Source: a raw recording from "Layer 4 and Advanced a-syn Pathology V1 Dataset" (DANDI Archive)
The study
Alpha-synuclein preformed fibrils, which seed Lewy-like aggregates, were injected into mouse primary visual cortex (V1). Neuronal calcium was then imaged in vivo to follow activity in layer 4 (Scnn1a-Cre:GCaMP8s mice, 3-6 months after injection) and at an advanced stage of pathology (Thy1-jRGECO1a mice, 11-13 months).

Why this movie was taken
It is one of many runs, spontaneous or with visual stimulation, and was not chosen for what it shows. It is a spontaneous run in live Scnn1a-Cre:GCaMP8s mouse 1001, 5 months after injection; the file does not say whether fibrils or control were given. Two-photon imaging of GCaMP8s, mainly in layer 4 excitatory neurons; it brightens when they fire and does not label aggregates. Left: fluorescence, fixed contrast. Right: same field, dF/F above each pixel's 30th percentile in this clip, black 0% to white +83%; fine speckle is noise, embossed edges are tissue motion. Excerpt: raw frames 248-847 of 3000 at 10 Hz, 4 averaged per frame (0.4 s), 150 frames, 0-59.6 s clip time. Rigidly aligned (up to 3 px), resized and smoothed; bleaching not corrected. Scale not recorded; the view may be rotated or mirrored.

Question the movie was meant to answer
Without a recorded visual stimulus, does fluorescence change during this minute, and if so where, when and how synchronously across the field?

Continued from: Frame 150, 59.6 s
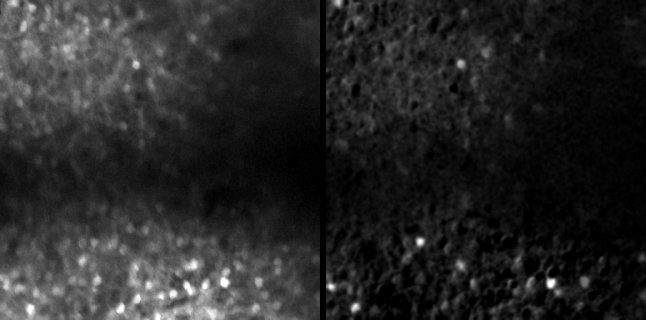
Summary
Layer 4 excitatory neurons receive thalamic and recurrent cortical input. Their spikes admit calcium, which brightens GCaMP8s, while the neuropil pools signal from many fine dendrites and axons. Throughout the minute, neuropil rose and fell over one to a few seconds, often stepping within 0.4 s, as at 5.2, 6.4, 12.8 and 14.4 s and in the abrupt falls at 20.8 and 24.4 s. The dim band and sparsely labelled margin changed by similar or larger fractions of their own baselines, so these swings span the field. They continued late, from a rise at 34.0 s to a low at 35.2 s and again at 53.6-54.8 s, around a sinking mean level. Most somata changed about half as much as the surrounding haze, so shared activity in fine processes probably contributes much, with some common brightness change possible. Somata joined selectively: one neuron beside a dark gap stayed bright at 13.6 s after the neuropil faded and flared again at 19.6 and 22.0 s. In the lower territory one neuron fired around 34 s and a cell at the same site was among four bright together by 52.4 s; others had taken over by 58.4 s.

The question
Largely answered. Fluorescence clearly changes without a recorded stimulus. Diffuse signal changes nearly in step everywhere: frame-to-frame changes in the upper and lower territories correlate at about 0.9, and averaging to 0.4 s hides finer timing. The upper territory swings somewhat more than the lower, about 21% against 12% at 6.4 s, but some steps, as at 19.6 and 22.0 s, are equal. Somata are far less synchronous: one outlasts the volley at 13.6 s, several fade out of step by 32.4 s, and lower-territory neurons hand over between 53.6 and 58.4 s. What stays unclear is how much of the field-wide change is neuronal. Tissue shifts around 38.0-38.8, 42.4-45.6, 49.6-50.4 and 59.6 s also make late comparisons of single cells less secure.

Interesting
1. The neuron beside the gap leads some volleys but barely joins others: it flares at 19.6 s, when neuropil rises modestly, yet gives little at 17.6 s, when it rises more. Late in the clip it is below its baseline. It may be coupled to the network only in certain states. Confidence is moderate for variable recruitment, low for the cause, as it may later have left focus. Longer recordings with motion-corrected, neuropil-subtracted traces could measure its coupling, with running and pupil tracked.

2. Mean fluorescence sinks, in the upper territory from about 26% above baseline in the first 20 s to 3% below in the last 20 s, while shared swings persist only slightly reduced. A change in arousal, bleaching or focus could cause this. Another spontaneous clip from this mouse stays level, though taken later in its run, so bleaching is not a full explanation by default. Confidence is high for the pattern, low for the cause. Field potential, pupil and a calcium-independent reference fluorophore would test it, and would show how much of each swing is neuronal.

3. Some somata dim over several seconds, slower than GCaMP8s after a short burst. Tapering firing is likelier than slow calcium clearance, but confidence is low. Cell-attached recording during imaging would separate them; comparing fibril with control mice could then test for a pathology effect.

